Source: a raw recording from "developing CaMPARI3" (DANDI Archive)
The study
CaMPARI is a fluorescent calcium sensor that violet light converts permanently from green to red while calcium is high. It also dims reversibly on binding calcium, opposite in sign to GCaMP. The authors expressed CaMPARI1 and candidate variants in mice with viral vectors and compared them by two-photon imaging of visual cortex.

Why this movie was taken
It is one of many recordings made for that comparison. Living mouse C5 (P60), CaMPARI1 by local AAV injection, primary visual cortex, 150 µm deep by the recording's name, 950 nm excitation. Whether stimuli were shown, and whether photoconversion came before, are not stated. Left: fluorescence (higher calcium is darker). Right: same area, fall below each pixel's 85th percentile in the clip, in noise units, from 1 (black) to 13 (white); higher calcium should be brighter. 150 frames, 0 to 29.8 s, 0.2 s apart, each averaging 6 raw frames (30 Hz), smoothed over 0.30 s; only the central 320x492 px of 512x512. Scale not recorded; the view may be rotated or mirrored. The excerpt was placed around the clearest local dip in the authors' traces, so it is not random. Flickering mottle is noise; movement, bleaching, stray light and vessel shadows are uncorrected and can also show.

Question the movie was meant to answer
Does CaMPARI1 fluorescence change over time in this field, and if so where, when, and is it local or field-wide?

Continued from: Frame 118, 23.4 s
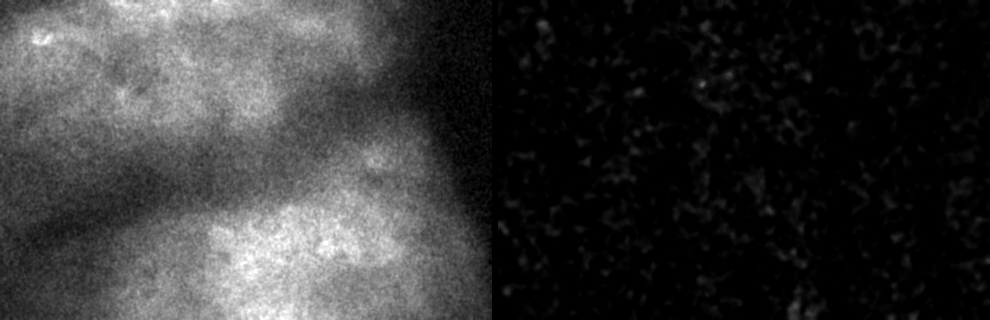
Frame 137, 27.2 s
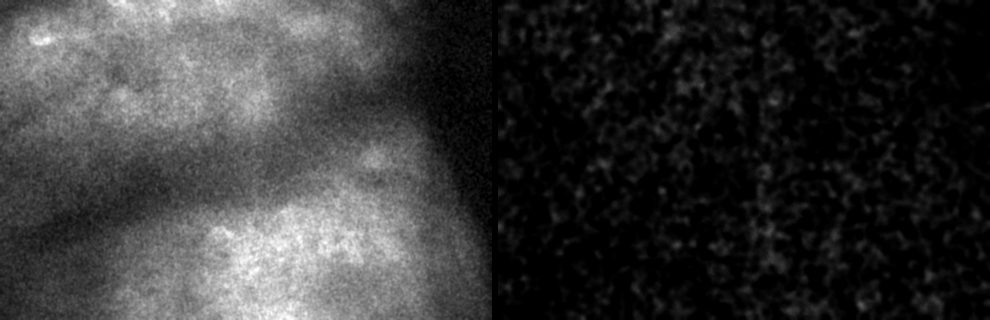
The neuropil settles to near its low-calcium baseline, then dims weakly across the whole field, which does not look like one cell or local circuit firing. Few dips remain at 24.6 to 25.2 s. Faint ones return by 26.0 s and become widespread by 26.6 s, persisting at 27.2 s on both sides of the vessel band and within its shadow, for a total fall of about 3.5%. Synchronous calcium entry into dendrites and axons could contribute. However, shadow and tissue fall together, while fine structure in the brightest neuropil keeps its contrast, so altered blood absorption or illumination fits at least as well, and a large change of focus does not. The far bright spot falls about as much again beyond the field.

Some dips also line up in a straight column crossing tissue and shadow alike. The column creeps slowly sideways from about 25.6 to 27.2 s while staying straight, which suggests a scanning effect and not a neural process.

A small focus low in the brightest neuropil lasts through about 25.2 s while its surroundings stay quiet, then merges into the general dimming. One neurite could be active there, but no cell outline supports it. An arc-shaped dip below the bright spot near the band at 26.6 s is largely lost by 27.2 s, too brief to call a calcium transient.

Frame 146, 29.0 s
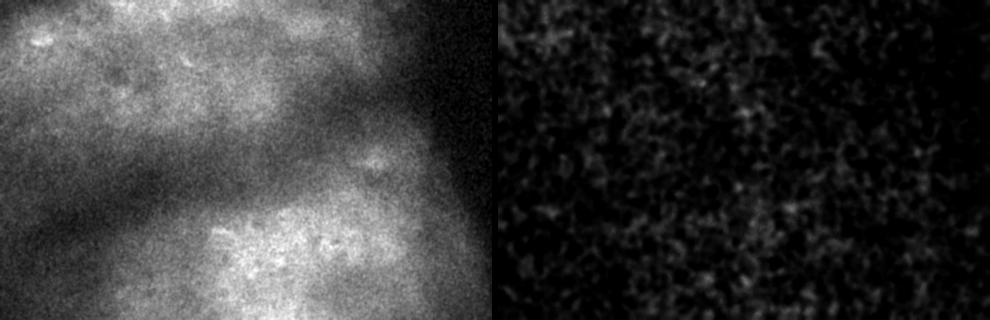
The neuropil stays weakly dimmed, easing slightly by 28.4 s before dimming again by 29.0 s to about 5% below baseline. Calcium entering many dendrites and axons could do this, but so could tissue movement or a change in blood absorption, and the tissue has drifted sideways by a fraction of a pixel since the quiet period. From about 28.4 s a short, bright process becomes distinct across the vessel band. The same process was visible around 11 s. High calcium would darken unconverted CaMPARI1, so a neurite returning to the focal plane is the likelier explanation. Weak dips also gather around the far bright spot as it begins to dim again, as they did before 6.8 and 15.8 s.

Two small foci appear at the brightest neuropil's edge near the band. One lasts from about 27.6 to 28.0 s. The other builds from 28.4 s and persists, on the same bright structure that dimmed at about 4 to 6 s and again near 19 s. Its three returns to one place suggest a neurite that is active repeatedly, or an edge that is unusually sensitive to movement.

The straight column of dips keeps creeping sideways through 28.4 s before blurring into the wider dimming, supporting a scanning effect rather than a neural process.

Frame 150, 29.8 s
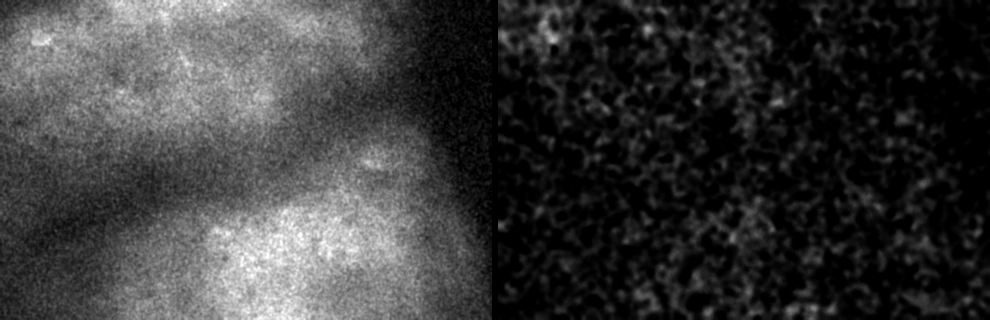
A dip builds at the far bright spot as the movie ends, which could be calcium entering a cell there again or a small movement of the tissue. The dip becomes distinct at 29.4 s and is the strongest local signal by 29.8 s, when the spot has lost about 13% and the field about 5%. It lies mainly on one flank of the spot, which shortens there, and the spot near the band also changes shape. A soma or dendrite at this site could be admitting calcium, but its recovery falls outside the clip.

Below the spot near the band, a thin curved dip sharpens from about 29.4 s and persists. Its shape would fit a neurite with raised calcium, or one leaving the focal plane. The focus at the brightest neuropil's edge fades by 29.6 s, and the short process across the band becomes less distinct.

CaMPARI1 fluorescence therefore does change here, both locally and field-wide, but no dip is securely neuronal. The strongest local one, at the far spot around 19 s, is the best candidate, because the spot lost much more than its surroundings while fine structure elsewhere kept its contrast. A sideways shift of about a pixel accompanied it, so movement is not excluded.

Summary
In this living visual cortex, CaMPARI1 labels a dense mesh of dendrites and axons, in which few cell outlines can be made out. Firing admits calcium, which binds the sensor and dims its unconverted form; pumps and exchangers then clear the calcium and fluorescence recovers.

The tissue dimmed by about 6% across the field from about 0.8 to 2 s and stayed low to about 9 s, with small foci lasting one to two seconds. It then brightened everywhere to a peak at 11.2 s, some 12% above its low point, and dropped again by 13.0 s. The structure at the far bright spot gave the strongest local dip: already weak at 13.2 s, it deepened from about 15 s, reached 28% below baseline at 19.2 s and was nearly gone by 22 s. The field had its own deepest dip, about 8%, at 19.4 s. Weak field-wide dimming returned from 26 s, and another dip lay at the spot at 29.8 s. The tissue slid sideways by about a pixel near 1 s and again from 17 to 20 s, but fine structure in the brightest neuropil kept its contrast.

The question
The movie answers partly. CaMPARI1 fluorescence does change, in two ways. First, brightness rises and falls across the field, including the vessel shadow by nearly the same fraction: low from 2 to 9 s, highest at 11.2 s, lowest at 19.4 s, falling again from 26 s. Second, a stronger local dip forms at the far bright spot, deepest at 19.2 s, when the spot has lost about 20% more than the field, with weaker dips there at about 7 and 29.8 s. Where and when are therefore fairly clear; the cause is not. The far spot is the best candidate for a neuron, but no dip is securely neuronal, because movement in depth and blood absorption are uncorrected. Faint straight bands that creep sideways across tissue and shadow add to several weaker patches, and are a scanning effect.

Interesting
1. The far bright spot is dimmest at about 7.0 and 19.2 s, 12 s apart, and is dimming again at 29.8 s. In other CaMPARI1 recordings of this dataset, including one from this mouse, many cells dim by 20 to 50% on a 12 s rhythm, which suggests a timed stimulus. The spot's dips fall near where that rhythm would place them. It could therefore be a soma or thick dendrite answering a stimulus. Confidence is moderate, with only two complete dips and a one-pixel tissue shift during the larger; axial shifts of a few microns can change the brightness of small structures (PMC7318612). The stimulus record, with a calcium-insensitive second label, would settle it.

2. The field-wide changes cross tissue and vessel shadow together. They do not follow the 12 s rhythm clearly, and their 12% rise is far larger than the roughly 1% population change seen with calcium-insensitive GFP at locomotion onset in visual cortex (PMC12119086). Illumination, depth or blood absorption could cause them. I am fairly confident that much of this is not calcium, but not of its source. A calcium-insensitive label with laser power, breathing and locomotion recorded would test it.

3. A small bright structure at the margin of the brightest neuropil dims three times in one place (about 4 to 6, 19 and 29 s), each for one to two seconds. One neurite could be active repeatedly, or the edge could be sensitive to movement. Confidence is low. Sparse labelling at higher magnification, repeated with known stimuli, would show whether such events recur in identified neurites.

